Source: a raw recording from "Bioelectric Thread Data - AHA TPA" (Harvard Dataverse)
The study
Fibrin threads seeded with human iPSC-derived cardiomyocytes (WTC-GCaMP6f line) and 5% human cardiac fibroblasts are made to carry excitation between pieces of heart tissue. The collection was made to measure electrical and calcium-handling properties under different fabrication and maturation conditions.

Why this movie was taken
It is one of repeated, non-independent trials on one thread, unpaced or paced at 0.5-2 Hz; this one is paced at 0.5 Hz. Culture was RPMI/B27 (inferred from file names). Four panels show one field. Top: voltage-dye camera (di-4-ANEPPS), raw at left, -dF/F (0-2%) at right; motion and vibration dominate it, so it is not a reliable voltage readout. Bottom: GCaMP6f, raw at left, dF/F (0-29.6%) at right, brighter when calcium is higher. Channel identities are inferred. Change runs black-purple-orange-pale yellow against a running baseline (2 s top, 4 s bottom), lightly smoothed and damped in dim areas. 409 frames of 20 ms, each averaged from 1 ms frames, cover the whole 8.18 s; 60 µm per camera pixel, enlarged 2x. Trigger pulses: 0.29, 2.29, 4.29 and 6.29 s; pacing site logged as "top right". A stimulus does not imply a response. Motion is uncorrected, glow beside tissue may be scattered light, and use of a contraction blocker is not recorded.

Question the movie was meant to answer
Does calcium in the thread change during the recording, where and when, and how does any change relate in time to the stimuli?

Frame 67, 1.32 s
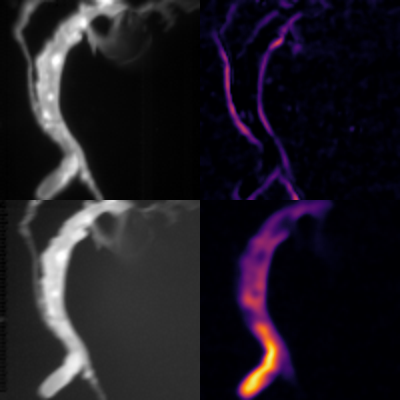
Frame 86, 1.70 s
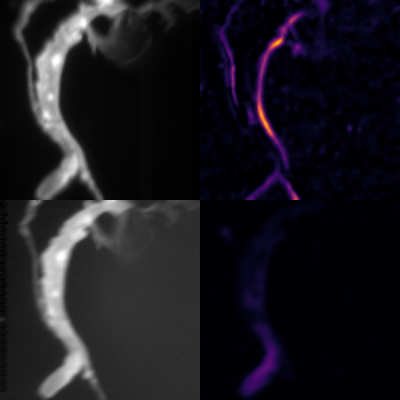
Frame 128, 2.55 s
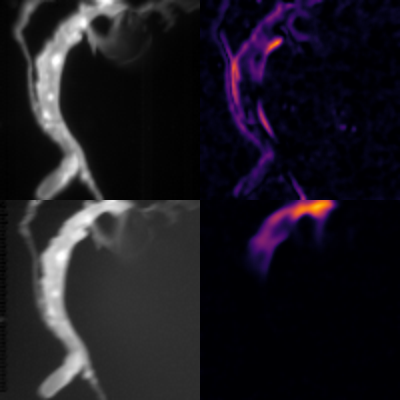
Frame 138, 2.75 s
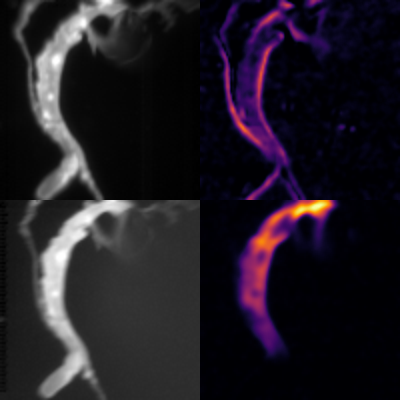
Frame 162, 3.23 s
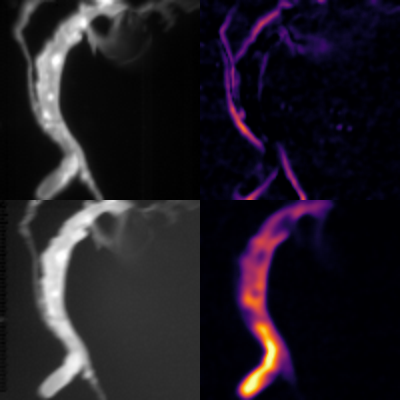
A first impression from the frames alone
A band across the neck has low calcium gain, and recovery steps abruptly there although activation passes smoothly. Seen: in every beat the neck shows a transverse band of lower GCaMP6f dF/F, weakest on its convex side, between brighter mid-cable and brighter lower cable. During decline (1.38, 3.27, 5.35 and 7.30 s) calcium is much higher just below the band than just above it, while the rising front crosses without an obvious stall. The notes describe two weak round patches and a bright fork, but not this boundary. Inference: the thread may be two segments with different release, removal or sensor level, joined at a region with fewer cardiomyocytes or more fibroblasts. Established: steep recovery gradients can favour block of early beats, so this is a candidate weak link for the alternate-pulse response in the companion 1.8 Hz recording.

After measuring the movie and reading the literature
Low-calcium band marks a slow junction in thread
In one lab-grown human heart-muscle thread, a short band with weak calcium signals was where every tracked wave (32 of 32) slowed most, and the only unpaced beat recorded began close to it.

Untestable here, and needed for any cause: staining of the band, usable voltage, depth, and pacing from below. All six movies show one thread.

The neck does carry a band of weak calcium signal. Its peak change is about two thirds of that on either side, at the same point in 6 of 6 movies. Resting brightness shows no bump and the absolute signal falls too, so bright inert material alone does not explain it. Movement is too small. Several other dips exist along the cable.

The reader's contrast, smooth activation with an abrupt recovery step, is largely wrong. In 32 of 32 tracked beats (36 detected), the largest activation step along the examined cable lies at this band. At 0.5 Hz it is 62-69 ms for 0.42 mm, against a median of 29-33 ms; it is also largest at 1.7 and 1.8 Hz and in the unpaced beat. A fixed window and a 20% threshold give 53-58 ms. Uniform conduction with the measured gains and up to 4 px of blur gives only 30-34 ms, so averaging and unequal gain do not produce it. The recovery step there is 4-16 ms larger than the activation step. Duration does not jump, 605 to 620 ms, but it shortens about 60 ms on the approach and recovery comes about 35 ms early at the band. A modest recovery difference is therefore real.

The reader's two checks separate. At 1.8 Hz the failure seen in the field lies far upstream, and earlier misses give no upstroke at the top, so the weak-link idea is not supported. The single unpaced beat did start nearby, 0.5-0.6 mm above the trough centre, then spread quickly upward and slowly down through the band. One beat shows proximity, not cause.

The best reading is a short, partly uncoupled junction (inference, about 60%). Against it, the paced delay scales little with rate, as a longer hidden path would give; that projection effect stays at about 20%. The larger unpaced delay argues otherwise, but rests on one beat that began close by. The concave edge shows little extra delay. Other gain dips slow waves only mildly or not at all, so low gain does not by itself predict delay. The cable narrows downward, so expansion mismatch is unlikely.

The nearest opened paper simulates myofibroblast bridges with delays of tens of milliseconds (PMC5081362). What is left as new is an unplanned example in one human thread with a matching calcium trough. The record does not mention it and no source paper was found.

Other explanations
1. Hidden path length (tilt or fold), about 20%. For: near-constant paced ratio. Against: the same pixels in the same direction cost 108 ms with a 31 ms median in the unpaced beat (ratio 4.3 to neighbours). But that is one beat starting nearby, where source-sink delay may add.

2. Two segments with intrinsically different calcium removal (reader's idea), about 10%. For: duration at and below the band is 50-60 ms shorter than at s68, and recovery is about 35 ms earlier at the band. Against: no duration jump at the activation step (605 to 620 ms).

3. Blur, averaging or unequal gain creating a false delay, below 5%. Simulated uniform conduction with the measured gains and 0-4 px blur gives 30-34 ms per 7 px, against 53-58 (20% upstroke) observed.

4. Motion, below 5%: 0.02 px or less and edge change 5% or less, against a deficit of about 7-16 points.

5. Static glow only, below 5% for the whole finding: could lower dF/F, cannot delay activation; resting F has no bump.

6. Narrow-to-wide expansion, below 5%: the cable narrows downward, 0.60 to 0.42 mm.

7. Band as the site of 1.8 Hz failures: not supported. The one in-field failed pulse dies at s20-28, well above; in the first 4 s missed stimuli give no upstroke even at the top.

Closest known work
NEAREST: PMC5081362 (opened), simulated cardiomyocyte strands bridged by a myofibroblast insert. Same: a local delay across a bridge (18 ms at 0.72 mm, 67 ms in its 1.2 mm example), with depolarisation spreading several hundred µm into neighbouring myocytes; it cites cultures relaying across up to 300 µm and myofibroblast-induced ectopic activity. Differs: 2D model with designed insert and known composition, voltage. Left as new: an unplanned instance in a human fibrin thread, with a coincident calcium-gain trough, in one preparation.

PMC6610482 (opened): human iPSC atrial-like layers with a narrow-to-wide step and fibroblasts; delay and block at high rates. Differs: expansion geometry, 2D; its spontaneous beat came from outside the field.

PMC6004416 (opened): human cardiomyocytes on fibrin microthreads, average calcium conduction speed 3.7-24 cm/s from 2-3 regions; no local delay in the passages read.

PMC13710728 (opened): human engineered tissues, drug- or injury-provoked arrhythmia at head/neck joints and injury borders.

PMC7113375 (opened, a check, one passage): loading by non-excitable cells slows conduction.

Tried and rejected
First script failed (imageio.v2 missing). Whole-patch registration gave near-zero shifts, so no motion-corrected rerun was made; small edge shifts may be missed. The first beat tracker jumped between beats in the upper cable at 1.7 and 1.8 Hz; a rate-of-rise tracker replaced it (a check stopped on an indexing error, a check complete), leaving 4 of 36 beats untracked. That crossing step is the maximum of eight overlapping windows, so it runs higher than the fixed-window 53-58 ms; the comparison is with the maximum over more windows elsewhere, and s below 30 was excluded. A diastolic calcium ramp before the unpaced beat was sought and not found (raw flat to about 0.3%); a smaller ramp would be missed. Lane analysis error fixed in a check. The bootstrap in a check adds pixel noise only, so its narrow origin (s=67) ignores blur and depth. Movie 003 refused.

